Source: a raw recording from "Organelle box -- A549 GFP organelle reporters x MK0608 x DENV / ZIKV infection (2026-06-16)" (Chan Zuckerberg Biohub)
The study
Live human A549 lung adenocarcinoma cells, each well carrying one GFP organelle marker and one mCherry virus reporter, are filmed with or without the matching virus (dengue or Zika), in DMSO vehicle or the viral replication inhibitor MK-0608.

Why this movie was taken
It is one of 16 fields of well C2 (dengue virus, DMSO vehicle), part of a set that also has uninfected and MK-0608 wells with the same marker. It was not chosen for what it shows and may be uneventful. Top left: GFP-TOMM20 (mitochondrial outer membrane), a maximum projection that may not span the whole cell depth. Top right: label-free phase, one plane. Bottom left: mCherry pAL40, a dengue infection sensor; from general knowledge, not the record, such sensors are anchored in the endoplasmic reticulum and enter the nucleus once cut by the viral protease. Bottom right: merge, GFP green, mCherry magenta. Spinning-disk confocal, 0.353 µm per pixel. Only 4 frames, at 0, 6, 12 and 18 h after the first; filming began a few hours after virus was added, dose not given. Cells can move, divide or detach unseen between frames. Contrast is fixed with gamma 0.7, bright parts can saturate, and bleaching, drift and focus are uncorrected.

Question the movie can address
Do the sensor's location, the mitochondria, and cell shape or number change over 18 h, and in which cells?

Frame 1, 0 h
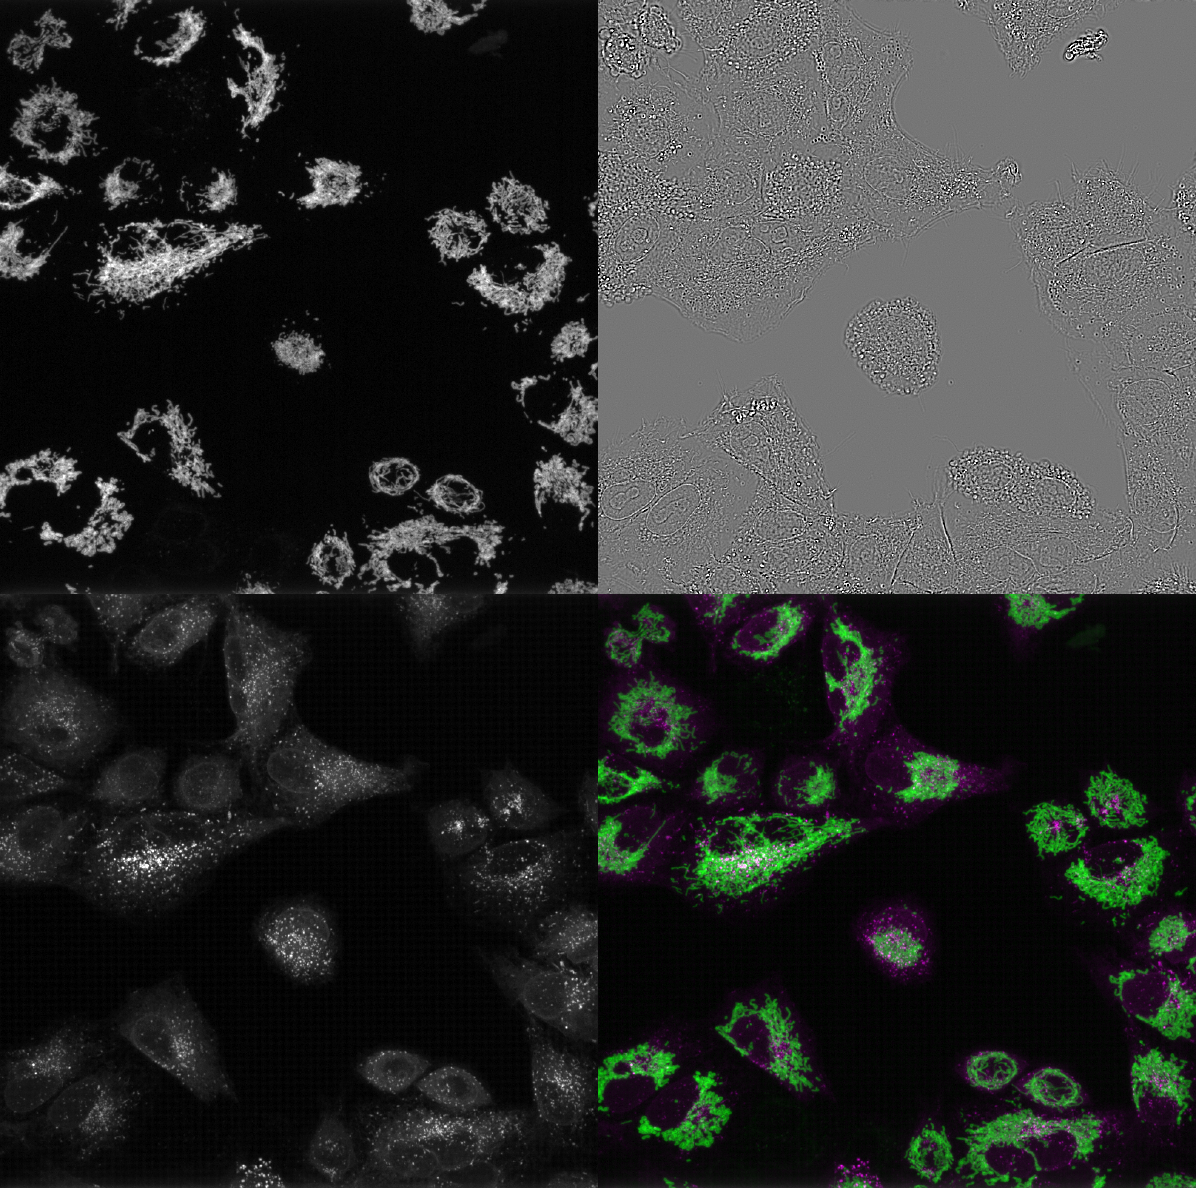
These A549 lung epithelial cells carry two reporters. GFP-TOMM20 sits in the mitochondrial outer membrane, and the mCherry sensor is probably tethered to the ER, where dengue builds its replication compartments. In other work, the viral NS2B-NS3 protease appears once the incoming RNA has been translated; cutting the tether would free mCherry to enter the nucleus. The movie therefore asks which cells reach that stage without inhibitor, and whether their mitochondria, shape or survival change with it.

At this point, a few hours after virus was added, no cell shows convincing sensor activation. Most nuclei are no brighter than their cytoplasm, several are outlined by a faint rim as expected for nuclear-envelope ER, and much of the mCherry lies in puncta beside the nucleus. Those puncta may be lysosomes, since mCherry resists degradation there, or sensor aggregates; they do not report infection. Infection could still be too early to register.

Mitochondria form threadlike networks around or to one side of the nuclei, without widespread fragmentation. Most cells are flat and spread in patches with open ground between them. An isolated compact, granular cell and small neighbouring pairs, possibly recent daughters, show that the population varies already. A few cells carry little GFP, so their mitochondria cannot be followed.

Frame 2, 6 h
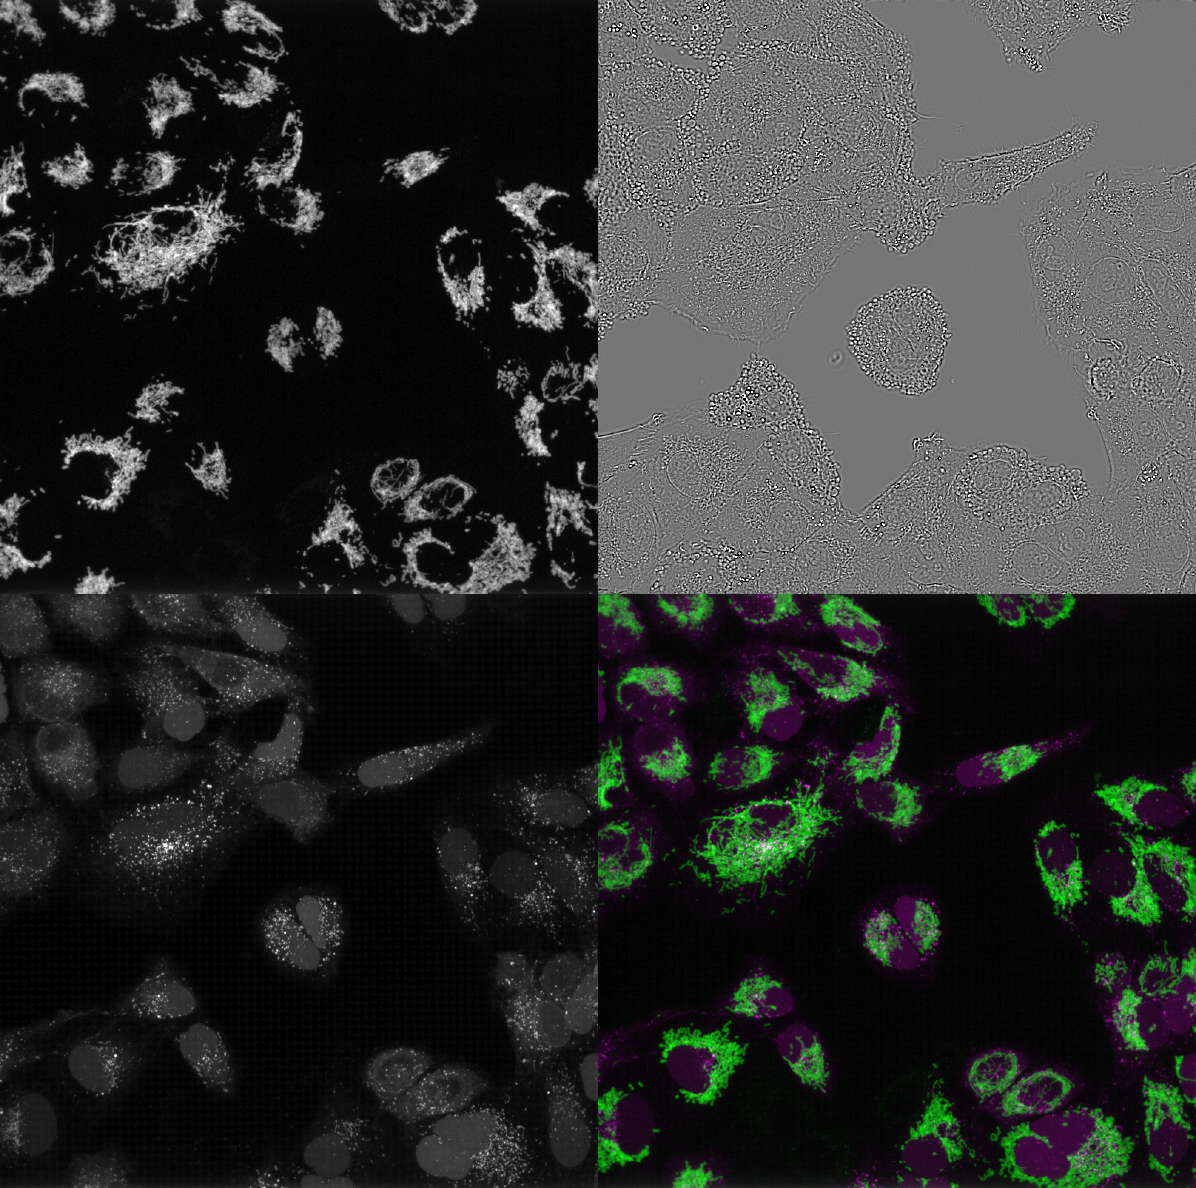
Dengue protease has probably become active in many of these cells. Their nuclei, no brighter than cytoplasm at 0 h, are now evenly filled with mCherry, as expected if NS2B-NS3 has cut the sensor from its ER tether. This implies that viral RNA has been translated, but not how much virus has been made. The response is uneven: the neighbouring pair with ring-like mitochondria and some upper-left cells show little nuclear accumulation, so they may be uninfected or at an earlier stage. Puncta persist in responding and non-responding cells, supporting the view that they do not report infection.

Mitochondria remain largely threadlike beside sensor-positive nuclei, so protease activity precedes any gross network collapse. The isolated compact cell now has two apposed nuclei with separate mitochondrial masses, probably after mitosis, though incomplete cytokinesis is possible. Two smaller cells near the former position of one lower-left cell may be its daughters. Both sites contain mCherry-positive nuclei, so activation need not have stopped division, whose order relative to cleavage is unseen. No widespread rounding or loss is evident.

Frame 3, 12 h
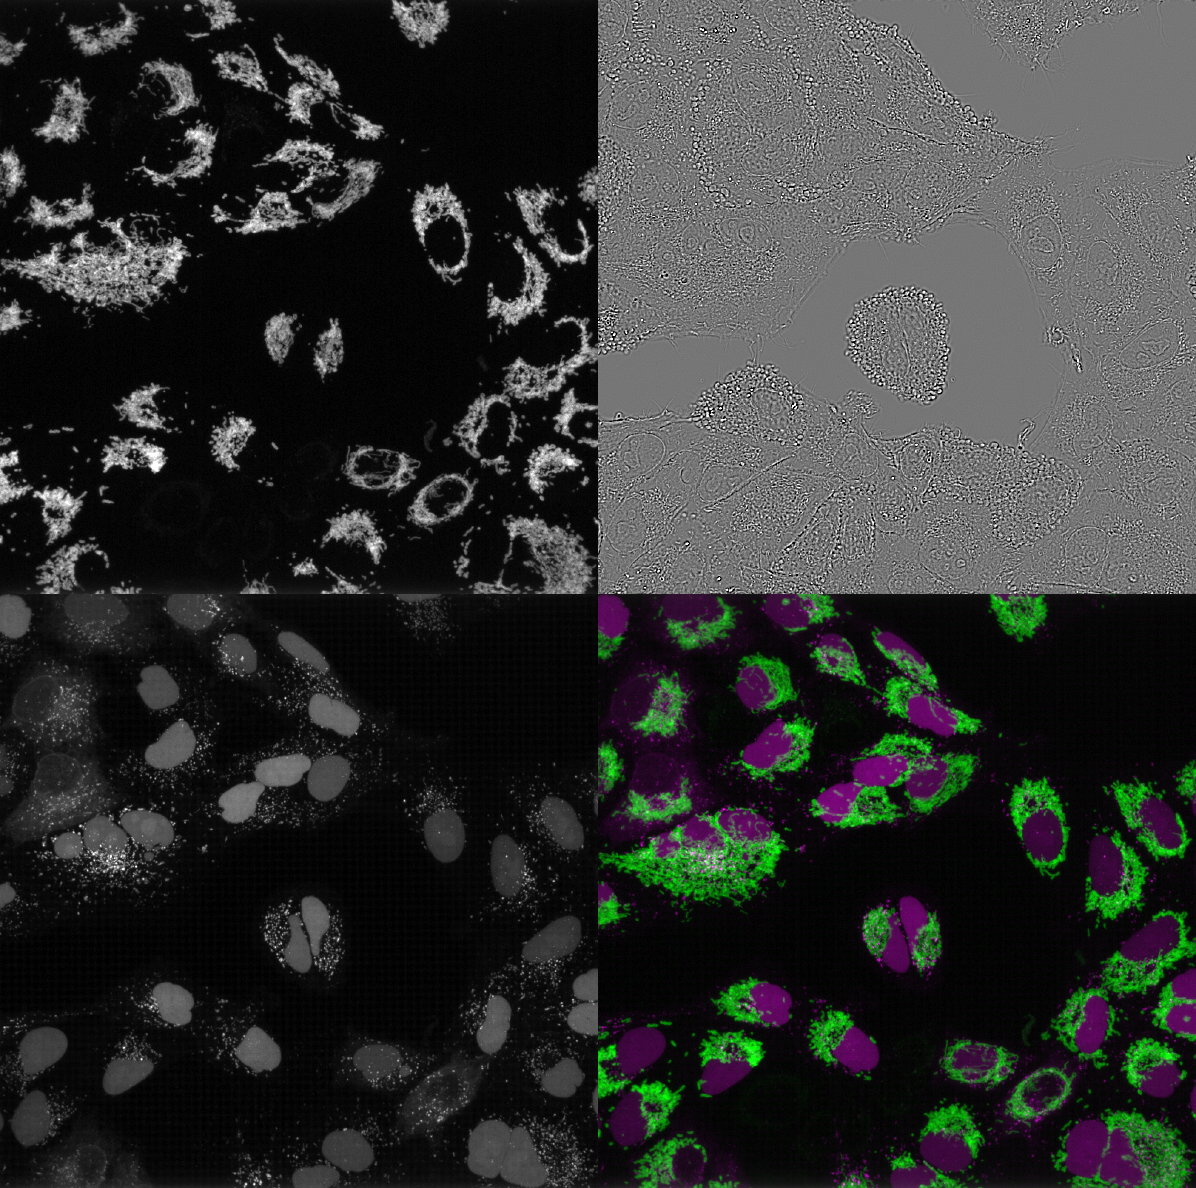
Sensor cleavage has gone further and spread to more cells. In most, mCherry now fills nuclei that stand well above a cytoplasm left dark apart from puncta, so little ER-tethered sensor probably remains uncut. The response is still staggered. In the neighbouring pair with ring-like mitochondria, both negative at 6 h, one nucleus has filled, with a small satellite body beside it, while the other has not, and some upper-left cells still have nuclei no brighter than their cytoplasm. Later entry, slower translation or spread from neighbours could each explain the lag.

Mitochondria remain connected. Many sensor-positive cells hold short, thick elements packed to one side of the nucleus, with stray rods nearby. In other work the dengue protease cleaves mitofusins and impairs fusion in A549 cells (PMC4696832), but uninfected cells of this set look similar, so the arrangement cannot be credited to virus here. The sensor-negative member of the pair keeps a ring of threads, which was its earlier shape.

The compact cell still has two apposed nuclei within one outline, making binucleation more plausible. The large upper-left cell now shows several filled nuclear bodies, but two nuclear outlines were already there at 0 h, as in the large lower-right cell, so their extra nuclei or lobes precede visible sensor cleavage. Cells remain spread, and the patches have extended into open ground.

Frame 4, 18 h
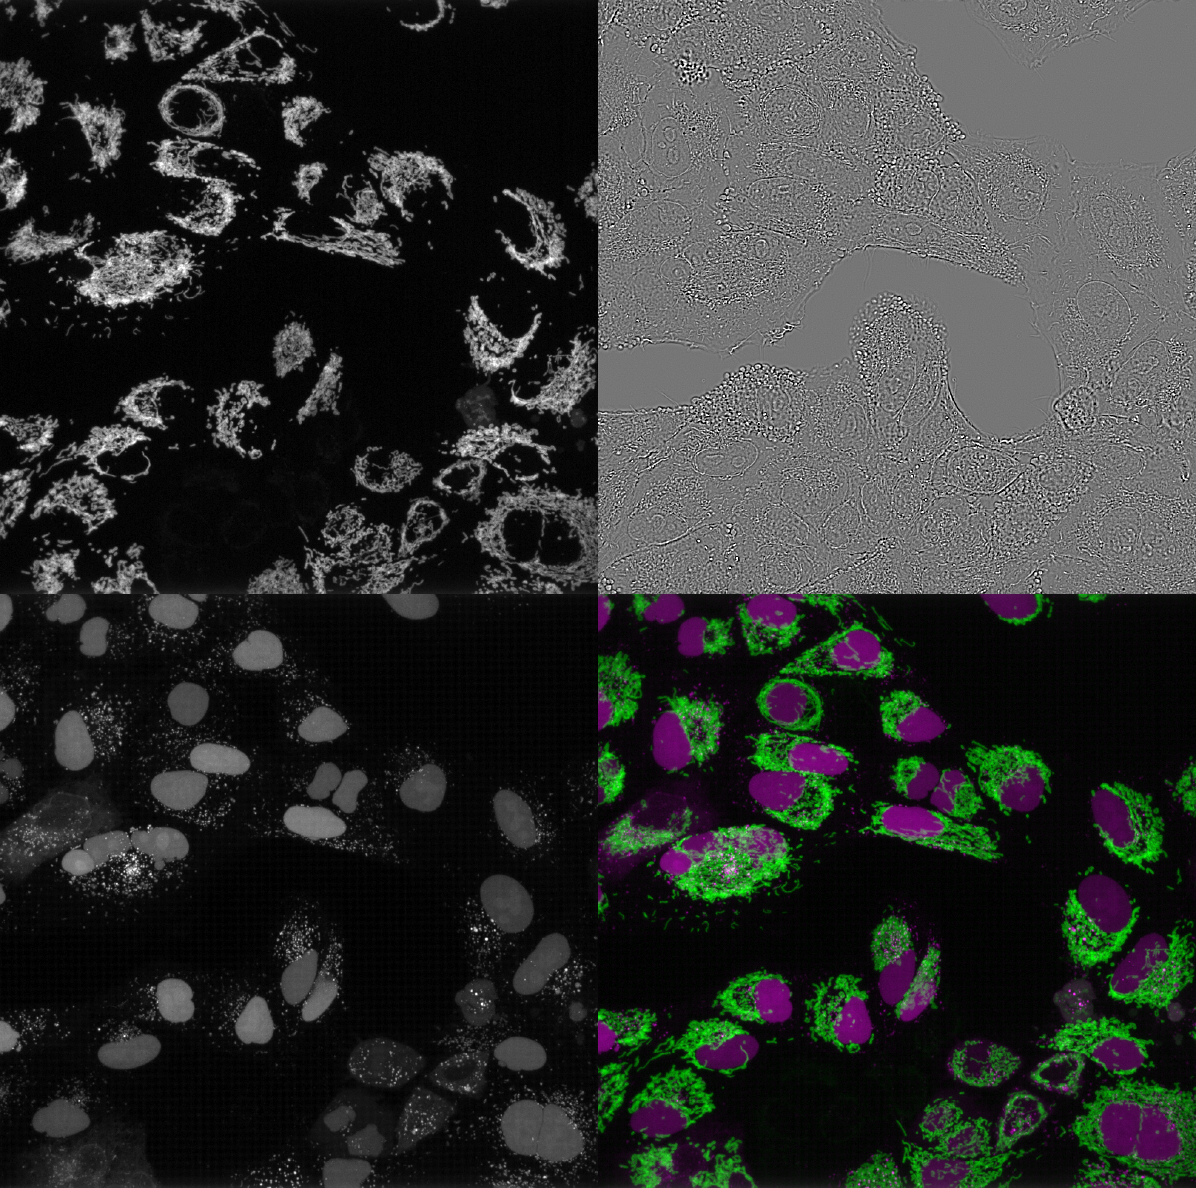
Infection as read by the sensor has neared a plateau without killing the population. mCherry fills nearly all reporter-positive nuclei, probably including an upper-left one that lagged at 12 h, and filled nuclei are only about a fifth brighter than six hours ago. The hold-outs, one upper-left cell, two small lower cells and a dim one at the lower edge, keep it in cytoplasm and puncta. In uninfected fields of this set mCherry stays out of nuclei for all 18 h, so the filling does depend on dengue.

Sensor-positive cells are still dividing. The cell of the ring pair whose nucleus was filled at 12 h is probably in mitosis: its body is compact and oval, and mCherry has spread through it with only a pale central band, as expected if nuclear-envelope breakdown releases the cleaved sensor. Next to it, two small irregular nuclei lie in a faintly mCherry-filled territory with separate mitochondrial masses, probably new daughters drawing mCherry back in. Both are therefore activated cells, despite weak nuclear signal. The two small sensor-low cells occupy the place of the sensor-negative ring cell and may be its daughters.

Mitochondria do not continue toward fragmentation. Sensor-positive cells hold long threads, one in a full ring, which weakens any link between mitochondrial shape and infection status.

The compact cell has elongated to join the lower patch, its two nuclei still apposed. One rounded, granular body with diffuse GFP and no mitochondrial threads may be a dying cell, but loss is not widespread.

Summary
These A549 cells carry an mCherry sensor that is probably tethered to the ER. Dengue's NS2B-NS3 protease, made once viral RNA is translated, would cut the tether and let mCherry enter the nucleus. At 0 h no cell shows this convincingly. By 6 h many nuclei are evenly but modestly filled. By 12 h most stand well above a cytoplasm dark apart from puncta, suggesting that little uncut sensor remains. By 18 h nearly all reporter-positive nuclei are filled, while an upper-left cell and a few lower cells lag. The sensor therefore reports a staggered start between 0 and 12 h, then a near plateau; it does not measure virus output. Two uninfected fields show no such filling over 18 h. In two MK-0608 fields filling is nearly absent at 6 h, partial at 12 h and common by 18 h, as if the inhibitor delays activation without preventing it; these come from one well per condition.

Mitochondria stay connected throughout. Some look short and thick at 12 h, but so do those of uninfected cells, and sensor-positive cells hold long threads at 18 h, so there is no steady slide toward fragmentation. Cells stay spread and fill open ground, and some activated cells probably divide: at 18 h one has mCherry dispersed through a compact body, and a neighbouring pair of small nuclei seems to be taking it back up. One rounded body may be dying. Protease activity thus comes without widespread collapse or loss in this window.

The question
Yes for the sensor, largely no for the rest. The sensor's location changes clearly: from cytoplasm and puncta at 0 h, to many nuclei at 6 h and most at 12 and 18 h, and the uninfected fields tie this to dengue. The exceptions are the upper-left cell, the two small cells where the sensor-negative ring-mitochondria cell lay, and a dim cell at the lower edge. Cells carrying little reporter cannot be scored. Mitochondria change arrangement without a consistent direction, and ring or thread shape does not separate positive from negative cells (12 and 18 h). Shape changes cell by cell, with no general rounding. Nuclei appear more numerous, but migration and six-hour gaps prevent a reliable count or lineage.

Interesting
1. Weak nuclear signal does not always mean no infection. A lower cell filled at 12 h has diffuse mCherry at 18 h with a pale central band, probably because mitosis opened its nucleus; a sister field shows the same diffuse pattern in a rounded cell with retraction fibres. Imaging every few minutes with a DNA label would confirm it. The two sensor-low cells beside it could share a low-permissive state or simply have received virus late; staining for viral RNA and NS3 and a check of sensor expression would tell.

2. The compact cell keeps two apposed nuclei with mitochondria split to either side from 6 to 18 h. The large upper-left and lower-right cells also hold several nuclear bodies, but both already showed two nuclear outlines at 0 h, before visible sensor activation, and apposed or lobed nuclei occur in uninfected fields. A viral cause is therefore unlikely for those two and unproven for the compact cell. Failed cytokinesis, fusion or lobed nuclei could explain them; membrane and DNA labels would decide.

3. Refractile granules fill or fringe some cells, including the sensor-positive compact cell and the sensor-negative pair at 6 h, and some uninfected cells too, so they do not track activation. They may be lipid droplets, vacuoles or surface blebs; I cannot tell which. Neutral-lipid, lysosome and membrane dyes would distinguish these.

